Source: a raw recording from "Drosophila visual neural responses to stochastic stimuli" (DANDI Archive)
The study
The authors alter ion channel expression in single cell types of the fly motion-detection circuit and ask how the timing of excitatory and inhibitory inputs relates to the speed tuning of the direction-selective T4 (light edges) and T5 (dark edges) cells.

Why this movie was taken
It is one of many recordings from flies of different genotypes, and was not chosen for what it shows. By its label (T4T5_GC6f_SloRNAi) this female is a genetic control: slo RNAi transgene with no target cell type. T4 and T5 in the optic lobe of the living fly express GCaMP6f (brighter when calcium rises), imaged by two-photon microscopy. Left: fluorescence. Right: change from each pixel's 25th percentile in this clip (dF/F, -40.9% black to +532.2% white). The clip is the first 59.69 s of a longer session; 195 frames, each averaging 4 raw frames, about 0.31 s apart, using the stated 13 Hz (a header says 3 Hz, taken as an error). Visual stimuli were used, but what was shown and when is not stored. Stripes or uniform flicker are probably stray stimulus light. Frames appear already motion-corrected, so black margins and jumps can occur; bleaching is uncorrected. Scale not recorded; orientation uncertain.

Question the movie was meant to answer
In this control genotype, does calcium in T4 and T5 change during the visual session, and if so where and when?

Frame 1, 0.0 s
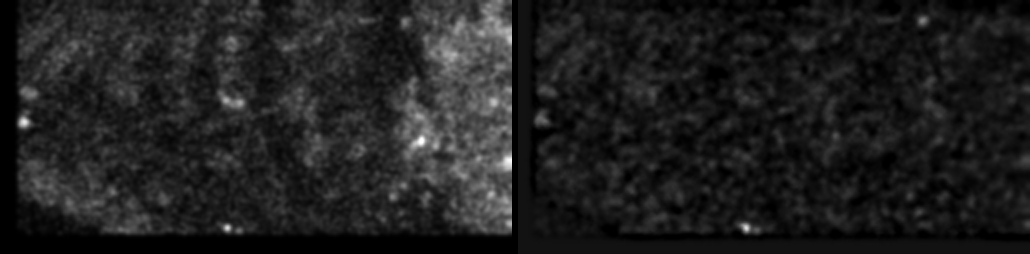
T4 and T5 are the fly's first strongly direction-selective neurons, T4 for moving light edges and T5 for dark ones. From other work, T4 dendrites lie in the innermost medulla and T5 dendrites in the first lobula layer; each combines excitatory and inhibitory inputs arriving with different delays from neighbouring points in visual space. Motion in the preferred direction depolarises the cell, calcium enters through voltage-gated channels, and GCaMP6f brightens, with a decay lasting some hundreds of milliseconds. Axons end in four lobula plate layers, one per preferred direction. The slo gene encodes the BK calcium-activated potassium channel, but the RNAi has no target cell type here, so the circuit should behave as normal.

At this moment most T4 and T5 processes sit near their low calcium level, since dF/F is dim and grainy almost everywhere. The densely labelled zone at one side is bright in raw fluorescence yet shows little dF/F. It is probably a cluster of T4 and T5 cell bodies, which other work places in the cortex of the lobula plate (PMC6797552); the faint parallel bands beside it, including the central row of varicosities, would then be lobula plate layers, though the orientation is uncertain. A few small spots are above baseline, probably single varicosities active spontaneously or by stimulus, although those at the field's edge could reflect slight tissue movement.

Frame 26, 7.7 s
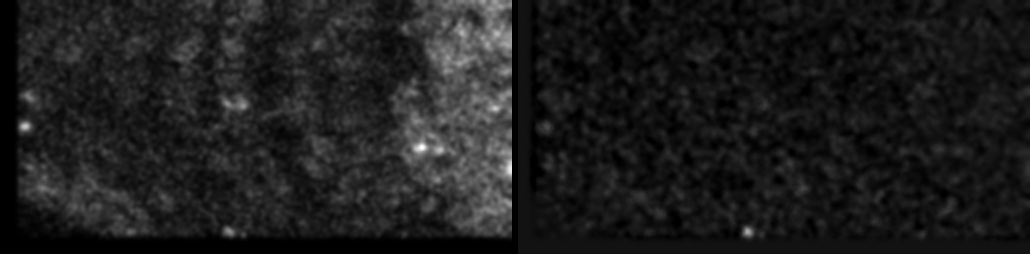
T4 and T5 stay near their calcium baseline for these eight seconds: no layer or group of processes brightens together, and the remaining dF/F grain is no larger than the flicker from frame to frame. Either no effective motion reached the part of the eye these cells serve, or their responses were too weak to detect. Quiet cells are plausible, since from other work T4 and T5 respond little to static scenes.

The small row of bright varicosities in the middle of the field, and the dense cluster of probable cell bodies, stay bright in raw fluorescence with little dF/F, so they probably hold much GCaMP or have steady resting calcium rather than firing transiently.

The spots above baseline at the start mostly fade within a second or two as the tissue settles by a small shift, which favours movement over activity for those at the edge. The one at the lower border remains for most of the interval, far longer than a single GCaMP6f transient; a structure moving across the edge is the simplest explanation.

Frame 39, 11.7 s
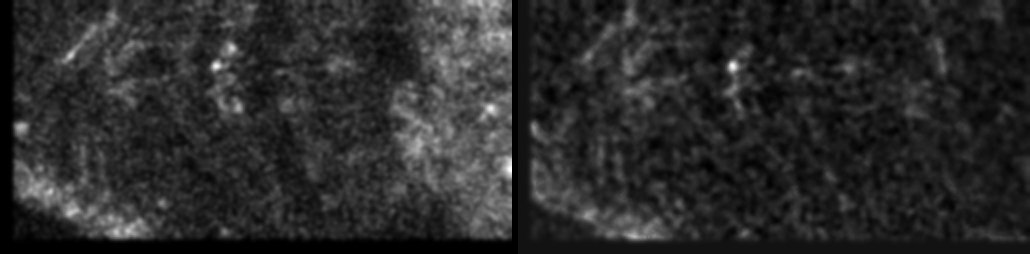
T4 and T5 begin to respond, with local calcium rises appearing one after another while the tissue stays almost still. Diffuse patches brighten in two of the bands that are probably lobula plate layers at about 8.3 s. Activity then appears farther along the layers: of two varicosities above the central row, one reaches about 270% above baseline at 10.2 s and stays high, while the other peaks at 9.8 s and halves by about a second later. This advance would suit a moving stimulus crossing neighbouring columns of the retinotopic map, though what was shown is unknown. In three other control flies of this dataset activity also starts between 8 and 10.5 s, which favours a visual drive over spontaneous firing.

A ring-shaped body at the border of the dense cluster rises by about 70% and holds to 11.1 s, probably one cell body with calcium in its cytoplasm. The oblique fibre rises from 9.5 s to about 150% by 10.5–11.1 s, and by 11.7 s the lower corner layer, a branching neurite and a strand between the layers follow. One bright spot in the cluster loses contrast, so a slight change in depth may contribute, but landmarks move sideways very little.

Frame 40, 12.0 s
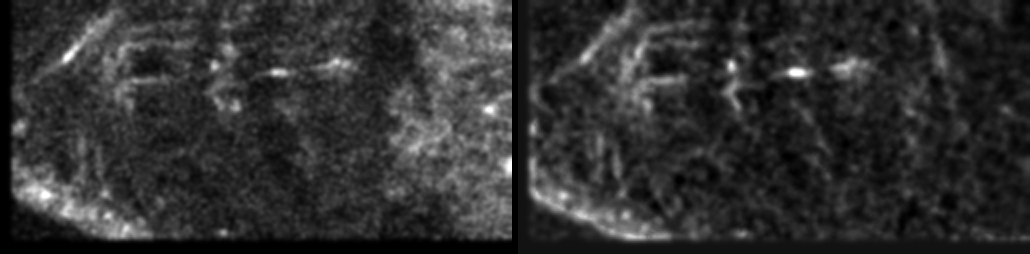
T4 and T5 calcium climbs sharply in a connected set of processes within about 0.3 s. The strand running across the probable lobula plate layers rises most at its inner varicosity, from about one to five times its baseline above rest, and the outer varicosity farther along it from about 70% to 170%. The oblique fibre more than doubles its rise, the branching neurite beside it shows parallel arms, and the lower corner layer reaches about 190%. GCaMP6f can brighten this fast, and landmarks hardly shift, so calcium entry explains the step better than tissue moving in depth; fine outlines appear because newly active processes stand out from resting neighbours.

The layer gains throughout, its interior as well as its border, and short parallel strands run from it toward the branching neurite. It is probably a dendritic layer, of T4 or of T5, sending excitation along these neurites to axons in the lobula plate. From other work, T4 and T5 cell-body fibres also cross the lobula plate (PMC6797552), so the crossing strand could be an axon or such a fibre. The cell-body cluster as a whole rises by only about 10%, as expected if large somata follow slowly.

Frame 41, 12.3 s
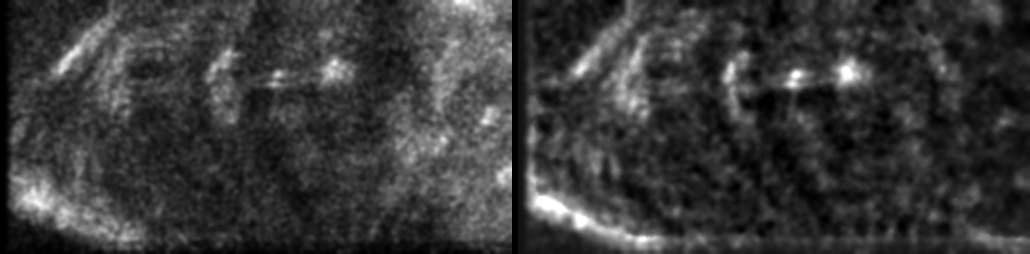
T4 and T5 calcium keeps rising in most of the set: the outer varicosity of the crossing strand reaches about 250% above baseline, the oblique fibre about 270%, and the branching neurite holds near 190%. The inner varicosity stays above 400%. Activity in one stretch of the layers is therefore building rather than passing from one terminal to the next.

The doubled look of the oblique fibre and of the inner varicosity does not show two neurites. The stored field shifts during this frame, and averaging positions before and after the shift duplicates and blurs structures; the margins change with it, so the tissue itself has moved little. The blur of the branching neurite and the apparent replacement of the central varicosity by a curved process can be explained in the same way.

The lower corner layer gains in its interior, to about 210%, while its border levels off. A rise that spreads through the layer is what calcium entry into many dendrites would give, though displacement still exaggerates the displayed dF/F along the outer edge. The probable cell bodies now average about 16% above baseline, so a weak, slower rise reaches them too.

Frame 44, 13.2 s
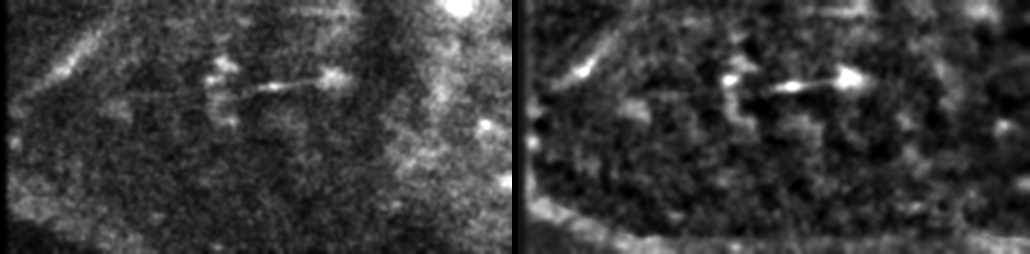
T4 and T5 activity peaks here, then starts to fall at different times in different parts of the cells. The inner swelling of the crossing strand is highest at 12.6 s, about six times baseline above rest, as are the oblique fibre and branching neurite; the outer varicosity and two varicosities by the central row follow at 12.9 s. The lower corner layer peaked earlier and falls to about 50% by 13.2 s. This order, probable dendrites first and terminals later, fits excitation passing from input to output, but different cells reached in turn by a stimulus would give it too.

The two central varicosities rise and fall within about a second, as GCaMP6f transients do, and the thin strand linking the inner and outer varicosities suggests one active process lying in the plane.

The dense cluster rises by about 25% on average by 13.2 s. A rounded body within it roughly doubles, probably one soma filling with calcium late and slowly. The stored field is displaced, but its margins close by the same amount, so the tissue stays nearly in place; the rim of high dF/F along the layer's edge at 13.2 s is displacement.

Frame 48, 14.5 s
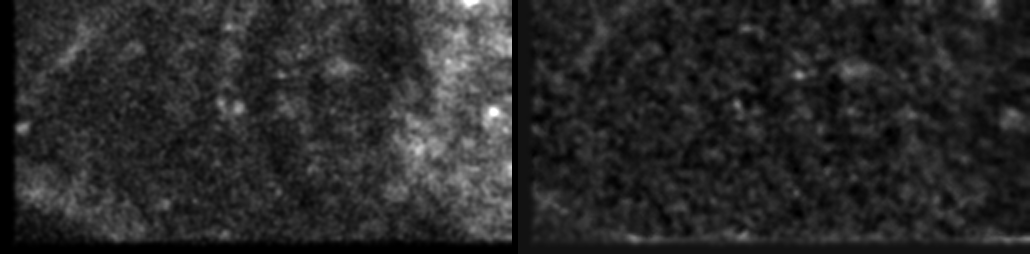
T4 and T5 calcium declines in step with GCaMP6f decay, ending the response that began near 8 s. From 13.2 to 14.5 s the inner swelling of the crossing strand falls from about 520% to 160% above baseline, the outer varicosity from 270% to 90%, the oblique fibre from 240% to 90%, and the varicosities by the central row reach baseline by 14.2 s. The fall is graded over about a second and the strand and fibre keep their positions once the field is aligned, so clearance of calcium explains it better than processes slipping out of view.

The rounded body in the dense cluster stays about 80–100% above baseline while the neurites dim, and the cluster as a whole falls only from 28% to 18%. Slow calcium clearance from a cell body, which has much volume for its membrane, would do this.

At 14.5 s the stored field returns to its former place and the margins reopen, which removes the bright rim along the lower corner layer. That rim was displacement, but the layer's true rise had already ended by 13.2–13.5 s. A central pair of varicosities is visible with little dF/F, like the resting row seen at first.

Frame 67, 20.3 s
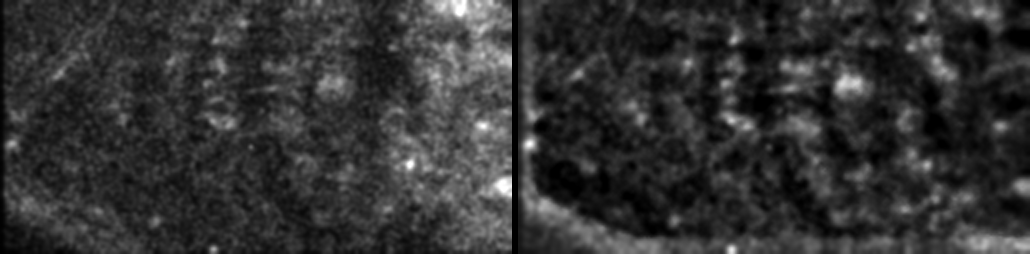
T4 and T5 finish returning to rest and then begin a second response. The oblique fibre and the crossing strand still carry residual calcium at 14.5–15.4 s and reach baseline by about 16 s, while the rounded cell body in the dense cluster takes until about 18 s, in keeping with slower clearance there. From about 16 to 19.4 s no layer or group of terminals brightens together. A spot in the cluster stands out by 18.5 s with little dF/F, weak evidence for calcium entry.

Activity resumes at about 20.0–20.3 s, some 12 s after the first onset. In one step the inner swelling of the crossing strand rises from about 50% to 185% above baseline, the broad varicosity at its outer end from 50% to 150%, and the branching neurite to about 100%, with a weaker rise in the oblique fibre. These are the processes used in the first response, so the same cells have probably been driven again.

The stored field jumps at the same moment, and the margins fill by nearly the same amount, so the tissue itself hardly moves. The jump makes displayed dF/F huge in the former margins and patchy over the central columns, but the rises named here remain when the field is aligned.

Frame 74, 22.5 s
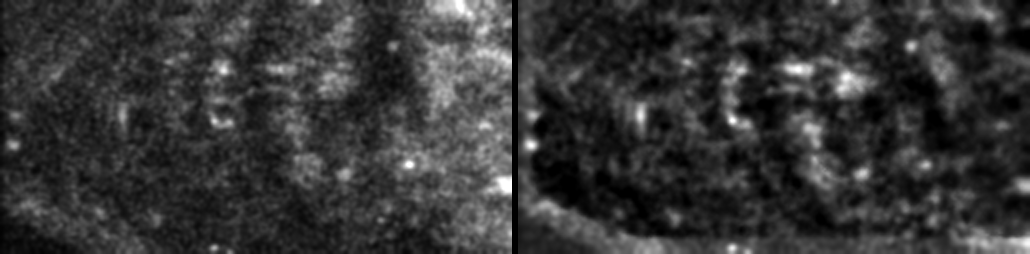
T4 and T5 stay active throughout, with calcium held up in the strand that crosses the layers and shifting among its neighbours. The broad varicosity at its outer end peaks at 20.6 s, about 220% above baseline, eases to 140% by 22.2 s and rises again to 180% by 22.5 s; the inner swelling peaks at 21.2 s near 250% and stays above 160%. Plateaus this long outlast a single GCaMP6f transient, so entry is probably repeated or sustained.

A short segment parallel to the strand brightens by 21.5 s. The short process on the far side of the central row is already lit by 21.2 s, dims at 21.5–21.8 s and is strongest at 22.5 s, about 200%, so it fires in two episodes rather than first emerging at 22.2 s. The outermost probable layer gains about 50% over a longer stretch, and a rounded cell body in the dense cluster reaches about 75%.

The displaced stored field holds one position for these two seconds, so sideways movement cannot produce these local changes. Some loss of sharpness in the cluster suggests a slight change in depth, which may contribute to weaker outlines, such as the fading of the oblique fibre.

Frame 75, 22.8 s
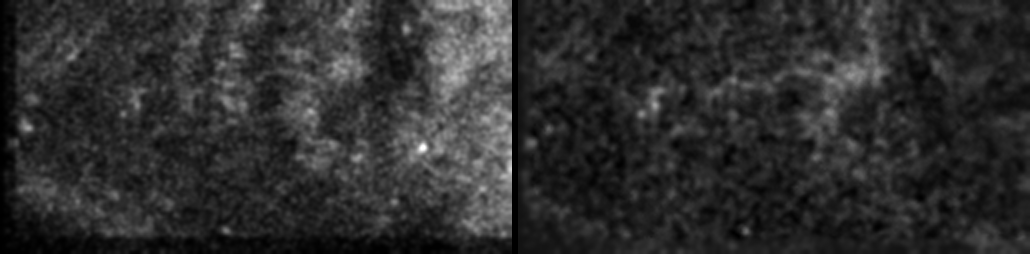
T4 and T5 remain active in this 0.3 s step, although the displayed dF/F collapses. The stored field jumps back and its margins reopen by the same amount, so what disappears is mainly the exaggeration caused by displacement. With the field aligned, the broad varicosity falls only from about 180% to 160% above baseline, the inner swelling of the crossing strand from 190% to 170%, and the short process beyond the central row from 200% to 150%. Declines of a tenth to a quarter are what ordinary decay or slightly weaker entry would give.

The short neurite segment loses its outline and a thin arched strand appears, but this frame averages positions before and after the jump, which blurs fine processes. A change in which neurites are active is possible but cannot be read from this step alone.

The central varicosity pair shows no reliable rise, so its earlier displayed signal was mostly displacement. The probable cell bodies change little as a group, and one rounded body stays about 50% above baseline. Activity is therefore still confined to one group of neighbouring processes across the layers.

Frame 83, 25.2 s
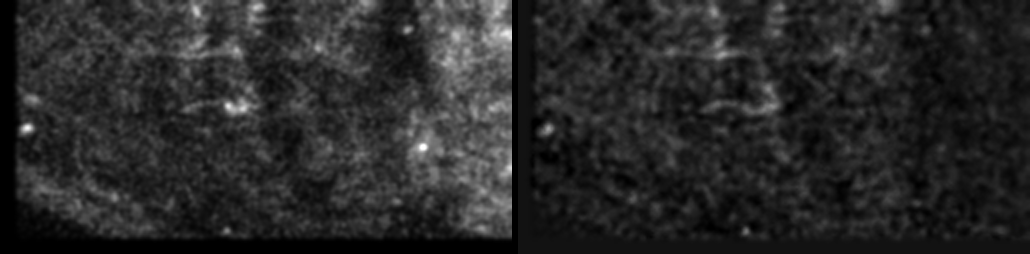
T4 and T5 activity winds down in one set of processes and moves to another. The stored field is displaced again at 23.1–23.7 s and returns at 24.0 s, but with this removed the decline is gradual: the broad varicosity holds near 160% above baseline until 23.4 s, is about 90% at 24.0 s and 30% by 24.9 s, and the inner swelling of the crossing strand follows much the same course. The short process beyond the central row fades more slowly. A fall by half in about 0.6 s suits GCaMP6f decay and supports real calcium entry in the broad varicosity.

As they fade, the central varicosity pair rises from about 15% at 24.3 s to 60% at 25.2 s, and two thin parallel strands sharpen, one joined to the pair and one beyond it. The pair and strand brighten together while the landmark spots hold position, so local calcium entry into a neighbouring group of neurites is the likelier reading, with a little focal drift still possible. The dense cluster stays near baseline, and the rounded cell body that was active returns to rest by 25.2 s.

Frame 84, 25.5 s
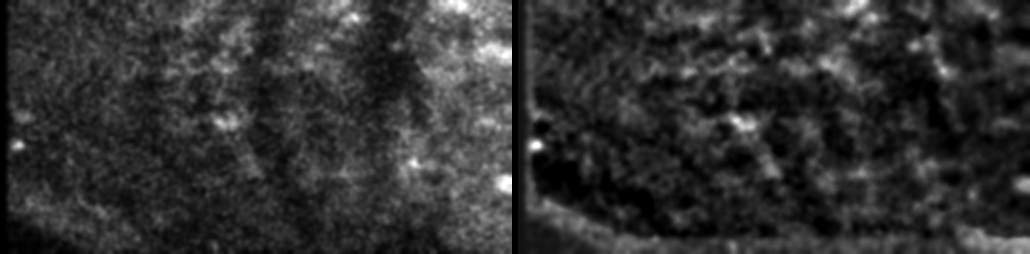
T4 and T5 show little change in activity in this step, despite the widespread rise in displayed dF/F. The stored field jumps, the margins close by the same amount, and landmarks move together, so the tissue itself stays nearly in place and the broad rise is an effect of comparing displaced structures with their old baseline. There is no need to suppose that the fly moved.

With the field aligned, the central varicosity pair stays about 55–60% above baseline and the two parallel strands beside it are still present, if blurred. Their activity therefore continues from the moment before. The broad varicosity is near 55%, slightly higher than before, and faint patches lie along the outermost probable layer, about 45% above baseline. These modest rises at several places across the layers suggest weak calcium entry in a larger group of terminals than before, without any one of them dominating. A slight change in focus could add to the blur. The dense cluster of probable cell bodies shows no clear rise.

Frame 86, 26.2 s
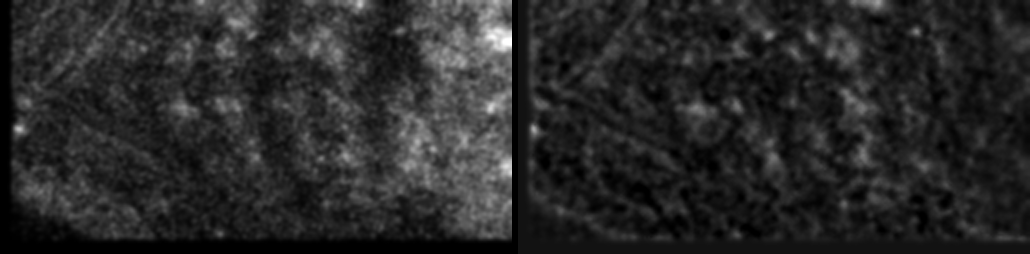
T4 and T5 activity passes from the central pair to other processes while the stored field moves back. The fall in displayed dF/F is mostly this return, and the former margin empties by the same amount, but some changes remain after alignment. The central pair drops from about 55% above baseline to its resting level by 26.2 s, while the broad varicosity region rises to about 90% at 25.8 s and 70% at 26.2 s. Patches also line up along the outermost probable lobula plate layer, about 60% above baseline, and a broad patch appears beside the central pair. Several columns of one layer therefore seem active together, if weakly.

Long fine strands become visible at 26.2 s, converging on the edge varicosities. They are probably T4 or T5 neurites bundled in the chiasm between the neuropils, and may stand out because calcium has risen in them; a slight change in focus would also sharpen them.

Bright spots beside the dense cluster dim over these frames, so focus probably does change a little. The cluster of probable cell bodies shows no clear rise.

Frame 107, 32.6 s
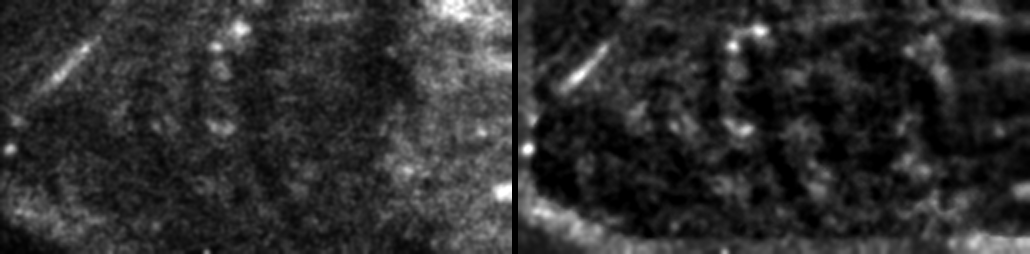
T4 and T5 rest for a few seconds in the middle of this interval, between the end of the second response and the start of a third. The patches along the outermost probable layer and beside the central pair fade slowly, with faint remnants until about 28.9 s, and from 29.5 to 31.4 s no layer or terminal group rises. A small spot at the lower border at 31.4 s is an edge effect.

Activity returns at about 32 s, again some 12 s after the previous onset. A faint patch appears between the central columns and the dense cluster at 31.7 s; the oblique fibre is about 55% above baseline at 32.3 s and 180% at 32.6 s, the branching neurite reaches 80%, and the lower corner layer and varicosities above the central row begin to rise. The fibre is also among the first strongly active processes here, as it would be if it carried signals toward the terminals.

The tissue does shift slightly at 32.0 s, by about 3% of the field's height. The larger jump at 32.6 s is matched by the margins closing, so it is mostly not tissue movement, and the rises in the fibre and neurite persist after alignment.

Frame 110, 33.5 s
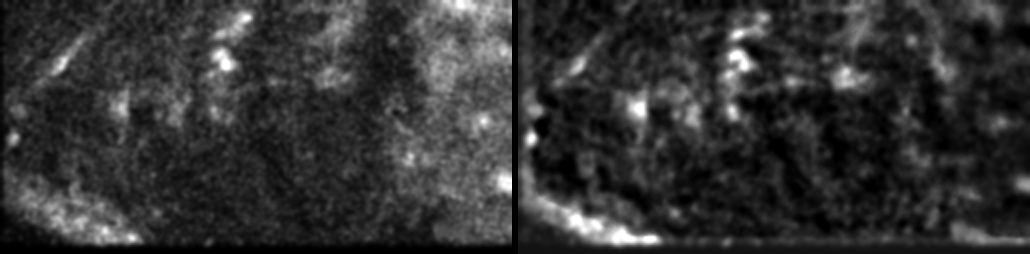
T4 and T5 calcium builds through a connected set of processes. The lower corner layer, probably dendritic, climbs from about 80% above baseline at 32.9 s to 170% at 33.5 s, with its interior near 65%, and the branching neurite between it and the central columns rises from 130% to 340%. Varicosities above the central row brighten in turn, one to about 210% by 33.2 s and its neighbour to 140% by 33.5 s. The crossing strand and its outer varicosity are still at rest at 32.9 s but reach about 220% and 150% by 33.5 s.

The spread from the layer and oblique fibre to the branching neurite and then to varicosities farther across the layers is what signals passing from dendrites toward axon terminals would give, or a moving stimulus recruiting cells in turn. The fibre itself is already declining.

The stored field keeps one position until 33.2 s and shifts at 33.5 s as its margins partly reopen. That shift alters displayed outlines, such as the curved central process, and exaggerates the layer's outer edge, but the increases remain after alignment. A slight change in depth may add to the change of outlines.

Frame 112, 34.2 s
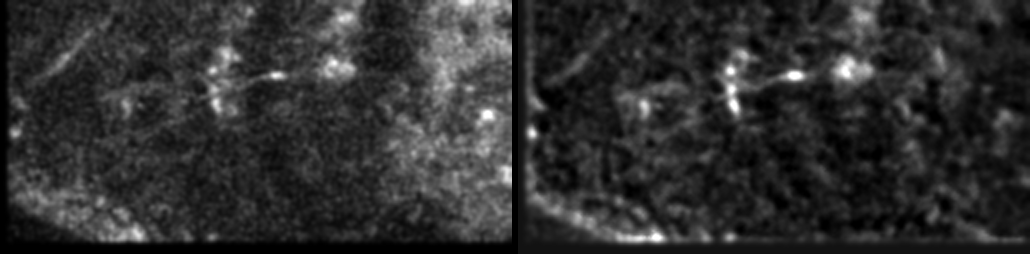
T4 and T5 repeat the response seen at 12–13 s, with the same processes active in much the same order. The inner swelling of the crossing strand rises to about 410% above baseline at 33.8 s and 500% at 34.2 s, and its outer varicosity to 230% and then 260%, while the lower corner layer has passed its peak and falls from 150% to 90%. The branching neurite declines from 330% to 190% and the oblique fibre from 120% to 70%. Central varicosities remain high, as a string of small beads.

The layer leads and the terminals follow on both occasions, by about half a second. A repeated visual stimulus driving the same cells would produce this, and the rounded body in the dense cluster supports it: it rises to about 80%, as it did after the first peak, and would be the slow response of a cell body.

The thin strand again joins the inner and outer varicosities, so it is probably one neurite crossing the layers. Landmarks shift a little as the stored field settles, and small changes in focus cannot be excluded, but movement would not by itself raise the strand while the layer falls and then the cell body.

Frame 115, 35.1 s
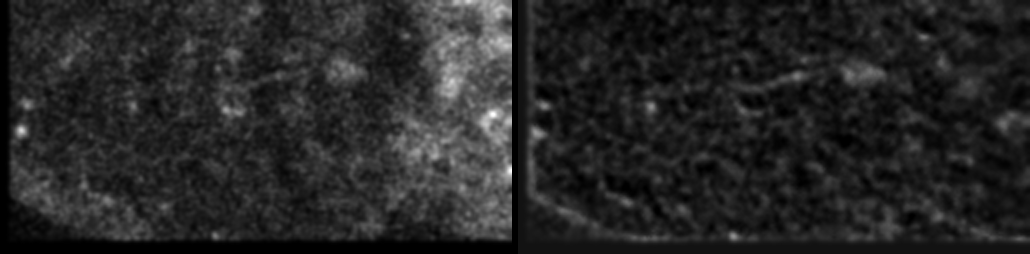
T4 and T5 processes dim together over less than a second as calcium is cleared. From 34.2 to 34.8 s the inner swelling of the crossing strand falls from about 500% to 140% above baseline, its outer varicosity from 260% to 90% and the branching neurite from 190% to 100%, while the lower corner layer and the central varicosities are close to rest by 34.8 s. The drop is as fast as GCaMP6f decay allows after entry has stopped, and it is graded, so the end of a shared drive is a better explanation than a change of plane.

The rounded cell body in the dense cluster behaves differently, staying 70–80% above baseline to 35.1 s. Slow clearance from a soma explains this more simply than refocusing, which would not spare it.

At 35.1 s the thin strand is still visible with its swelling about 140% above baseline, and the outer varicosity holds near 100%, so some calcium remains or continues to enter there. The dense cluster loses some sharpness and landmarks slide slightly, so a small change in depth probably accompanies the decay and may account for the small arc that replaces the beads.

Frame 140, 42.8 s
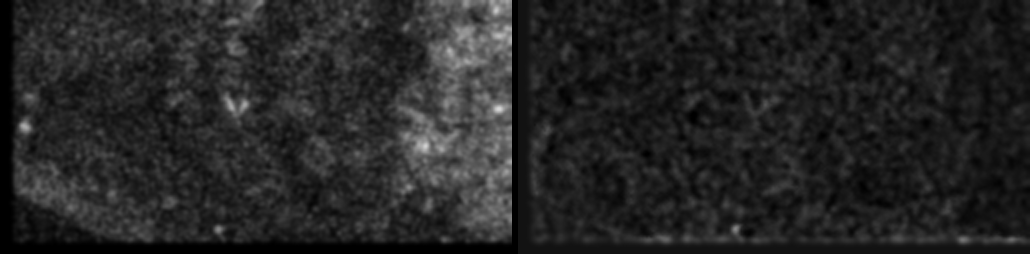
T4 and T5 give one of their clearest local responses here, at two separate places in the probable lobula plate layers at once. A patch between the central columns and the dense cluster starts to rise at about 36.0 s; by 36.6 s two varicosities above the central row leap to about 320% and 200% above baseline. The sites peak near 37.2–37.5 s, at about 410% for the brighter varicosity and 300% for the patch. The patch halves in about 1 s and the varicosity in about 1.6 s, and both are near rest by 40.3 s. A fall this slow outlasts a single GCaMP6f transient, so entry is probably repeated or sustained.

The stored field jumps at 36.3 s and returns by 36.6 s with its margins, after which the tissue is steady. The bright spot in the dense cluster remains present through the peak, so loss of focus is not needed to explain the response. The rounded cell body stays about 80% above baseline until 38.8 s and then fades.

From 40.3 s the field rests near baseline. The central pair sharpens by 42.8 s with little dF/F, probably through slow focal drift.

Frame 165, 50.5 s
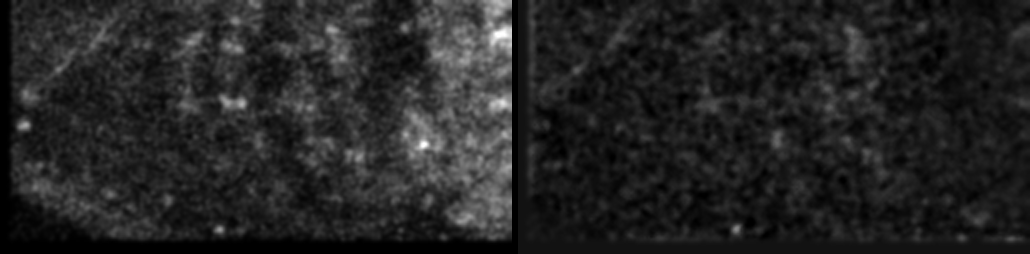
T4 and T5 respond weakly in this interval, after resting until about 44.9 s. The next activity starts at 45.2 s as patches in the outer probable layers, about 60–70% above baseline, and by 45.8 s fine processes beyond the central row are lit as well. All have faded by 47.1 s.

A second, different set follows. By 47.7–48.0 s a band of strands runs from the edge varicosities toward the lower corner layer, and by 49.2 s strands fan out on both sides and converge on one varicosity. They are probably T4 or T5 neurites in the chiasm that leads to the dendritic layers, and weak calcium in them would make them stand out. A rounded body at the base of the dense cluster rises to about 90% above baseline near 48.6 s; its ring-like outline suggests a single cell body, active when the strands are. By 50.5 s one oblique strand stays clear and weak patches line the outermost layer.

The edge varicosities and central pair hold position apart from small shifts, so movement in the plane does not explain these changes. Slow focal drift could sharpen the faint strands, but would not readily brighten one cell body among unchanged neighbours.

